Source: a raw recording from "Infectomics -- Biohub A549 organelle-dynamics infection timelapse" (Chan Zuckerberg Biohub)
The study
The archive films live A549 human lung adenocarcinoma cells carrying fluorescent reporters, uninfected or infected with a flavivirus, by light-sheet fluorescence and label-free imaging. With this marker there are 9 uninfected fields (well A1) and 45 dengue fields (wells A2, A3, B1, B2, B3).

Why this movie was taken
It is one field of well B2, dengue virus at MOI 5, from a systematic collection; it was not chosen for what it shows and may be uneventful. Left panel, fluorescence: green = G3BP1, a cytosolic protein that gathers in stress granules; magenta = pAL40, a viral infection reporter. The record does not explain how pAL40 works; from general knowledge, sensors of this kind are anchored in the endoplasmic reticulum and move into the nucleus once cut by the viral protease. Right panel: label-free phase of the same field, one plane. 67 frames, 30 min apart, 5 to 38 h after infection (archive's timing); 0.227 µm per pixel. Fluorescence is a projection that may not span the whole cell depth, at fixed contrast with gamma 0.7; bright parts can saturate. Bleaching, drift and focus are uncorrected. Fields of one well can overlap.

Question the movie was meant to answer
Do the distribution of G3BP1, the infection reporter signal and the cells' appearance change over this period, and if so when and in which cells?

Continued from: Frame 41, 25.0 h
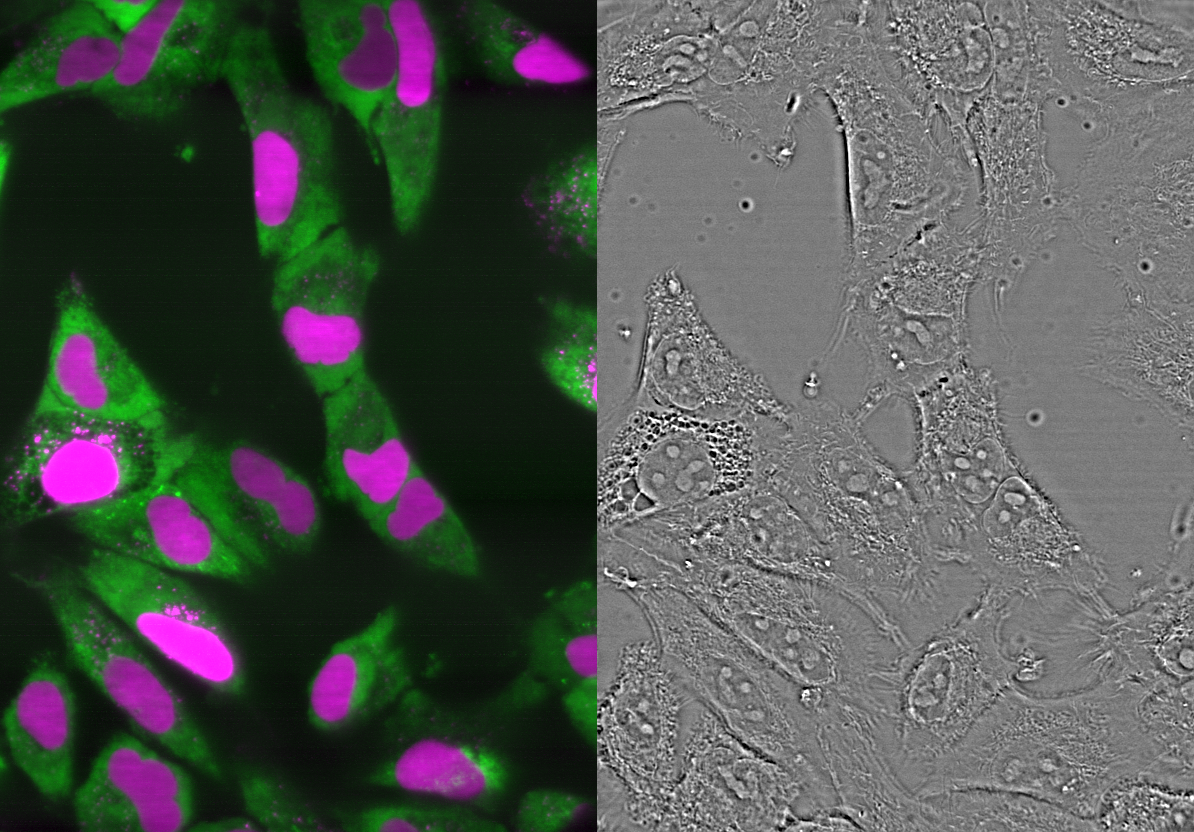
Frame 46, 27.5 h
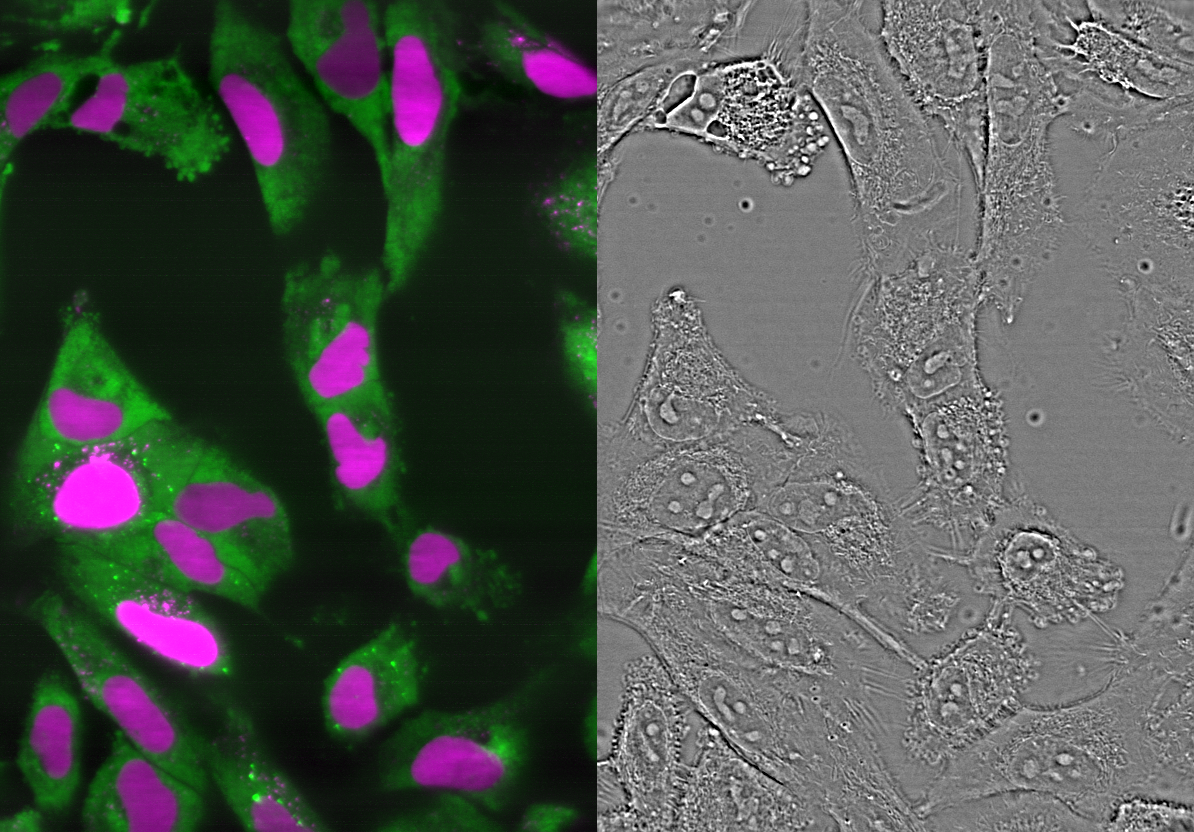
The left-edge high-reporter cell's vacuolation is reversible. Vacuoles still pack its cytoplasm at 26.5 h but are gone by 27.0 h; the cell then lies flat, with an intact nucleus and G3BP1 filling the former holes. Such fast clearance suggests that the vacuoles emptied or fused with the surface, as swollen endolysosomes or macropinosomes might, though ER swelling is not excluded. Small G3BP1 foci then dot its cytoplasm by 27.5 h, possibly stress granules following the swelling.

Vacuolation meanwhile starts in an upper-left cell by 26.0 h and intensifies, with surface blebs by 27.5 h. Its nuclear pAL40 is only moderate, so high reporter is not required.

The likely stress-granule response extends to more cells. A cell entering across the lower border shows sharp G3BP1 foci from 25.5 h, and the small compact cell, once scalloped, forms distinct foci by 27.0 h that persist. The upper chain breaks apart again, and its lowest cell detaches and contracts, with a ruffled edge but an intact nucleus. Nuclear pAL40 shows no general rise.

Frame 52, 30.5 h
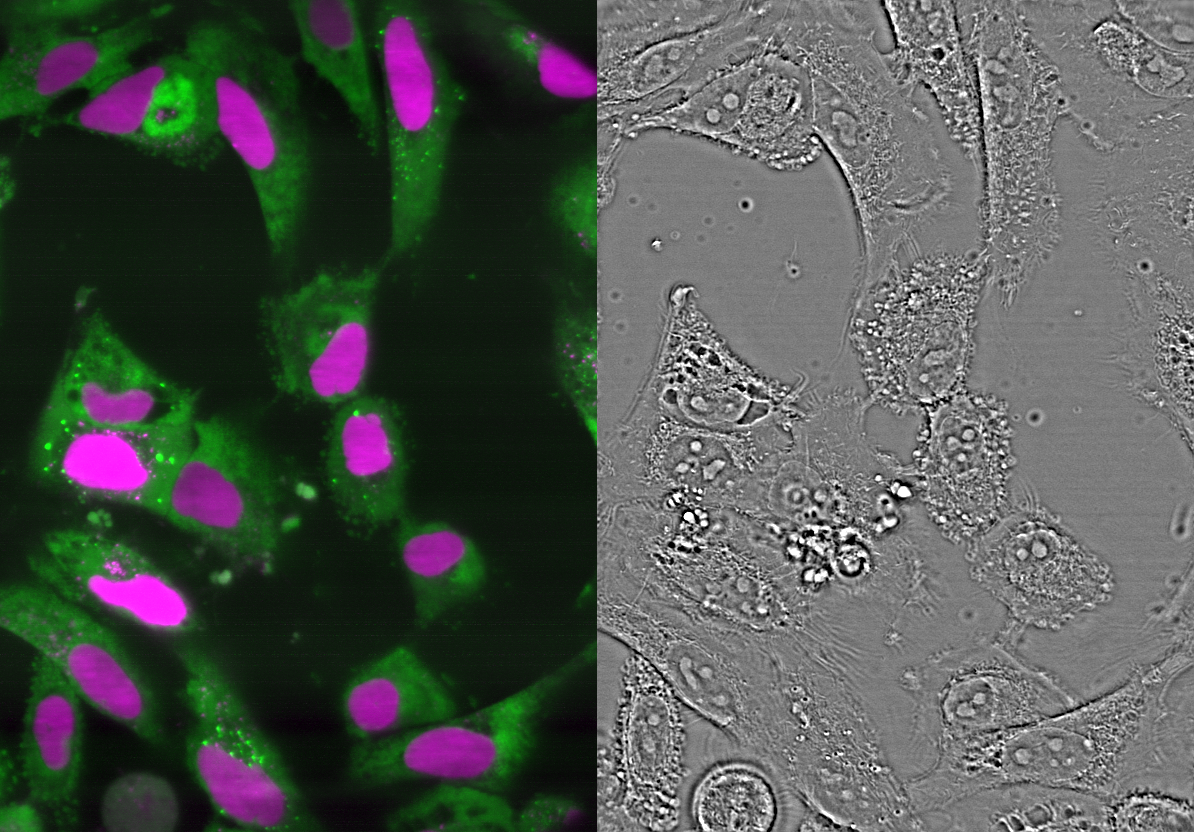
The spindle-shaped cell between the two saturated-nucleus cells dies abruptly. Its nucleus is still intact at 27.5 h, but by 28.0 h only phase-bright debris remains, with scattered G3BP1-containing bodies. This fits apoptotic fragmentation and follows hours of G3BP1 foci, but infection is not proven as the cause: both high-reporter neighbours survive. The adjacent waisted nucleus becomes oval, supporting deformation rather than mitosis.

Vacuolation begins in the triangular cell above, sister of the cell that died, by 28.0 h; larger vacuoles then indent its nucleus. The upper-left cell instead clears its vacuoles by 28.5 h, another reversal, then builds a G3BP1-rich ring beside its nucleus. That is probably cytoplasm packed around remnant vacuoles or engulfed material, as it is too large for an ordinary granule.

G3BP1 foci enlarge around the left-edge nucleus and multiply in the cell that entered across the lower border. They fade in the compact cell, while the earlier lower-border cell keeps only a smooth G3BP1 patch, and fine foci appear in the tall upper-right cell, so granules remain dynamic. A lower-left cell rounds up by 30.0 h with dim, mixed signals; mitosis and death are both possible. Nuclear pAL40 shows no general rise.

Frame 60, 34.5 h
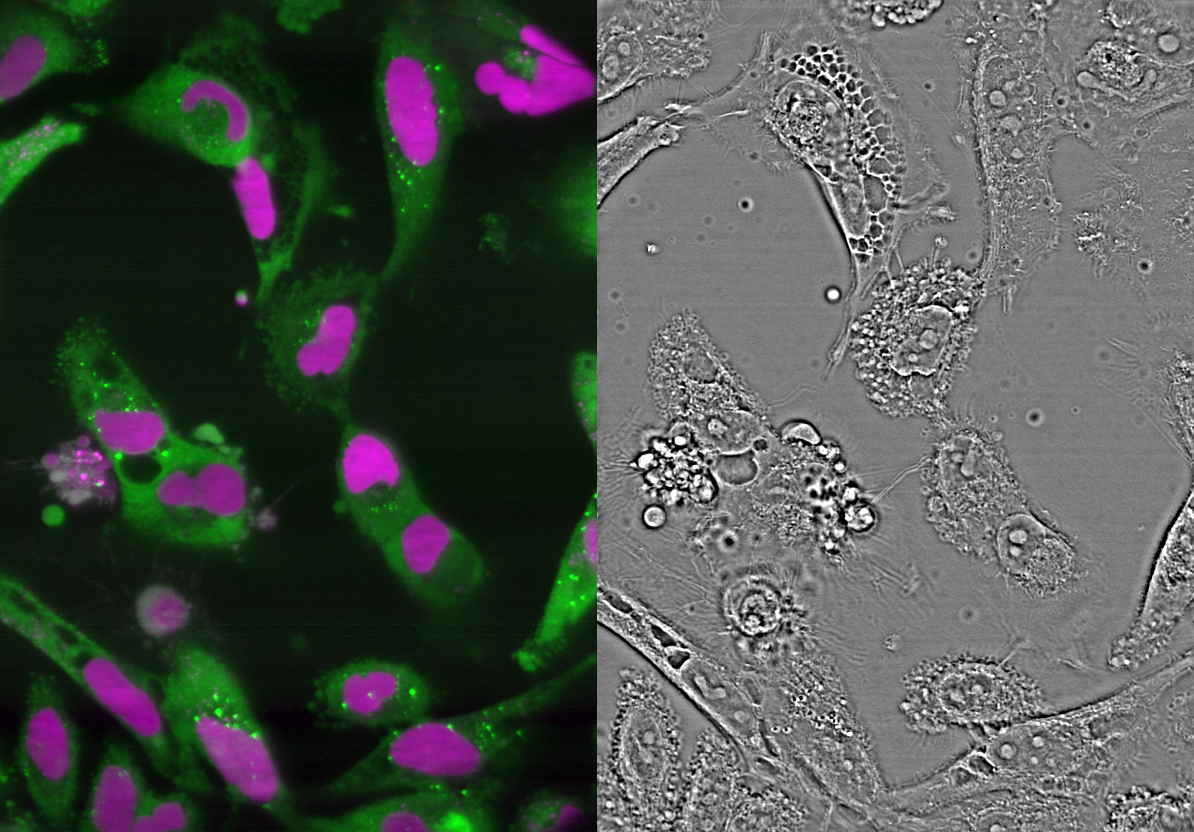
Both cells with saturated nuclear pAL40 on the left die. The left-edge cell keeps G3BP1 foci until 32.0 h, contracts and blebs by 32.5 h, and by 33.0 h is a cluster of bodies containing both markers, as in apoptosis. The lower one, the first to activate its reporter, fills with vacuoles and G3BP1 foci from 31.0 h, contracts from 32.0 h and rounds by 32.5 h; its pAL40 then fades steeply, leaving a dim sphere on retraction fibres, probably because its membrane has become leaky. Their near-simultaneous deaths fit advanced dengue infection, but reporter overload or a shared stress could contribute.

The rounded lower-left cell divides by 31.0 h and its daughters re-form nuclei, so it was mitotic.

The triangular cell loses most of its vacuoles and its nucleus regains shape. Vacuoles instead pack the cell beside the upper-left one into a honeycomb from 32.5 h, while the latter's G3BP1 ring disperses and its nucleus curls around the remnant. Granules become commoner: sharp G3BP1 foci return in the compact cell and lower-border cell by 32.5 h, appear in the left pair, and multiply in the tall upper-right cell. Nuclear pAL40 brightens in one middle cell, whose nucleus is also indented, so compaction may contribute.

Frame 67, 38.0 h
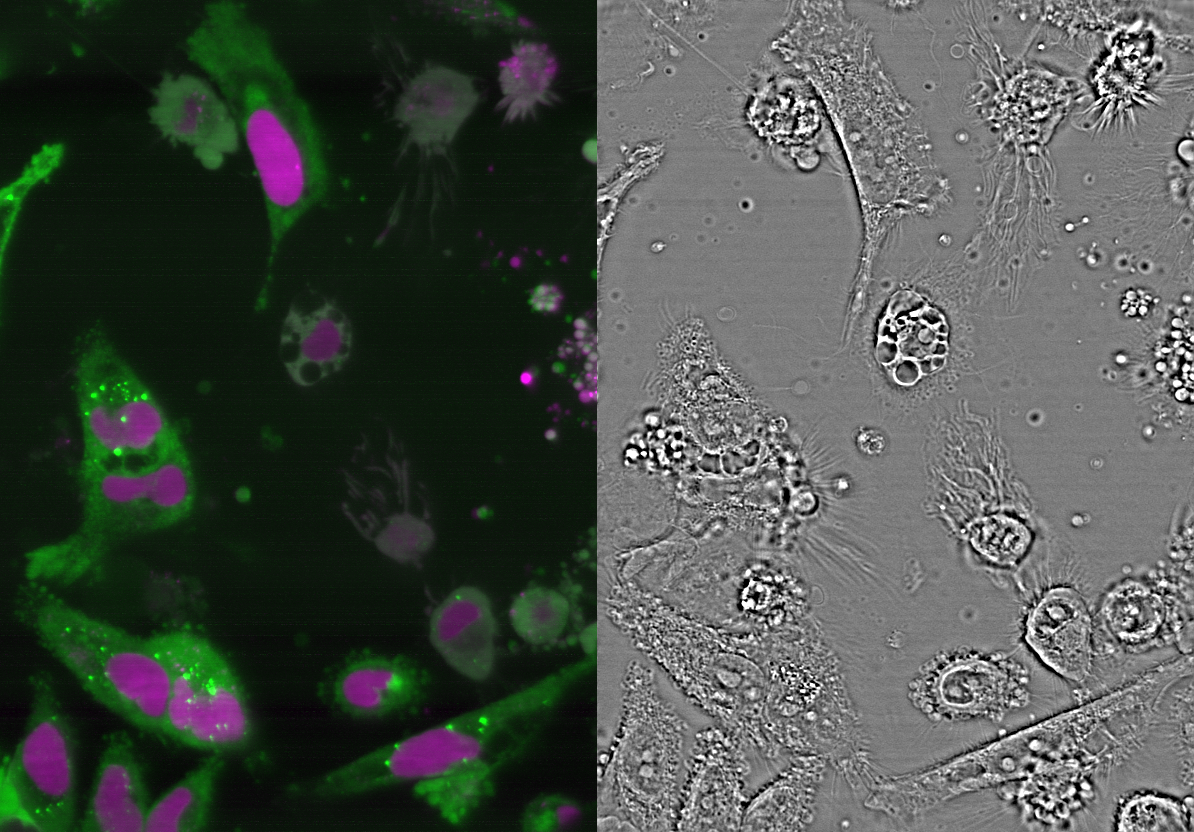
Cell death now spreads through the field, including cells with only moderate nuclear pAL40. The upper-left cell collapses by 35.5 h, and the tall upper-right cell, dotted with G3BP1 foci at 35.0 h, contracts by 35.5 h and becomes a dim sphere on retraction fibres by 36.0 h. Another cell, crowded with bright G3BP1 foci as it crawls in from the right, rounds and fades by 36.5 h. The middle pair, still flat at 36.0 h, follows: its upper cell blebs by 37.0 h and both round and fade by 38.0 h. Fading of both markers without full fragmentation suggests leaky membranes, as does the dead lower high-reporter cell, which swells into a large dim balloon by 36.0 h before emptying. A right-edge cell instead breaks into bodies, as in apoptosis. Late dengue infection is plausible, and uninfected fields of this experiment show no comparable wave of death, though stress from infected neighbours remains possible.

The ruffled cell above that pair rounds, vacuolates and dims by 37.5 h. The triangular cell, which had cleared most of its vacuoles, stays spread with G3BP1 foci, and the honeycombed cell also clears its vacuoles and keeps a bright nucleus.

G3BP1 foci persist or grow in the left pair and several lower cells, which remain spread. Neither granules nor reporter level alone predicts death by 38 h.

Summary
Dengue protease can cut reporter proteins, while viral RNA can trigger a translation block that condenses G3BP1 into stress granules. At 5 h, these A549 cells had smooth G3BP1 and dim nuclei. Nuclear pAL40 then rose in most cells from about 9 h and levelled off from about 17 h. A left-edge cell saturated by 10.5 h and a right-edge cell by about 9 h, while a central cell rose only after 14 h. Two uninfected fields of the same experiment kept dim nuclei through 38 h, so cleavage followed by nuclear import is the likeliest explanation. Cells meanwhile migrated and divided repeatedly until about 19 h, probably once more at the upper border by 21.5 h, and once by 31 h.

Likely stress granules appeared in one cell at 15 h, largely dissolved by 19 h, then arose in other cells from 19.5 h and became commonest after 30 h. Vacuoles filled several cells from 24 h, sometimes reversibly. One granule-bearing cell died by 28 h and two high-reporter cells by about 33 h. Death spread from 35.5 h, yet several granule-bearing cells remained spread at 38 h.

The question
Yes, all three readouts change. Nuclear pAL40 rises in most cells between about 9 and 17 h, at different times in different cells (9, 12.5 and 17 h frames), and falls late as cells die. G3BP1 forms foci from 15 h in a minority, first below the upper group, later in lower, left and upper-right cells; several are obvious at 35 h. Appearance changes through vacuolation from 24 h (25 h frame) and death from 28 h, widespread by 38 h. Two uninfected fields show no such nuclear rise, packed vacuoles or wave of death, and no similar increase in foci, while another dengue field shows the same broad pattern. This ties the changes to infection at the level of fields. In single cells the cause is less certain, because virus is not independently marked. Neither readout alone predicts death.

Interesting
1. Vacuolation can reverse. One high-reporter cell, which entered at the left edge at about 16 h, cleared its packed vacuoles between 26.5 and 27 h and re-spread, although it died by 33 h. The triangular cell cleared most of its vacuoles and was still spread at 38 h. Macropinosomes, endolysosomes or swollen ER could be responsible. I am confident of the reversal but not the organelle; dextran uptake with ER and LAMP1 markers would test it.

2. Dying cells take two forms. Some fragment into bodies; others shrink to dim spheres on retraction fibres, losing both markers, and one later balloons and empties. This could mean apoptosis versus early membrane rupture, or stages of one process. The forms are clear, the mechanisms uncertain; caspase and membrane-permeability dyes, with caspase inhibition, would separate them.

3. Reporter and granules are uncoupled in time. Nuclear pAL40 has levelled off by about 17 h, but most granules form many hours later and come and go in individual cells. Virus may suppress granule assembly early, as flaviviruses are reported to do (PMC6613768), and lose that control later, or late stress may override it. I am confident of the order in this field, not the reason; staining for double-stranded RNA and phosphorylated eIF2α at 12, 20 and 32 h would test it.

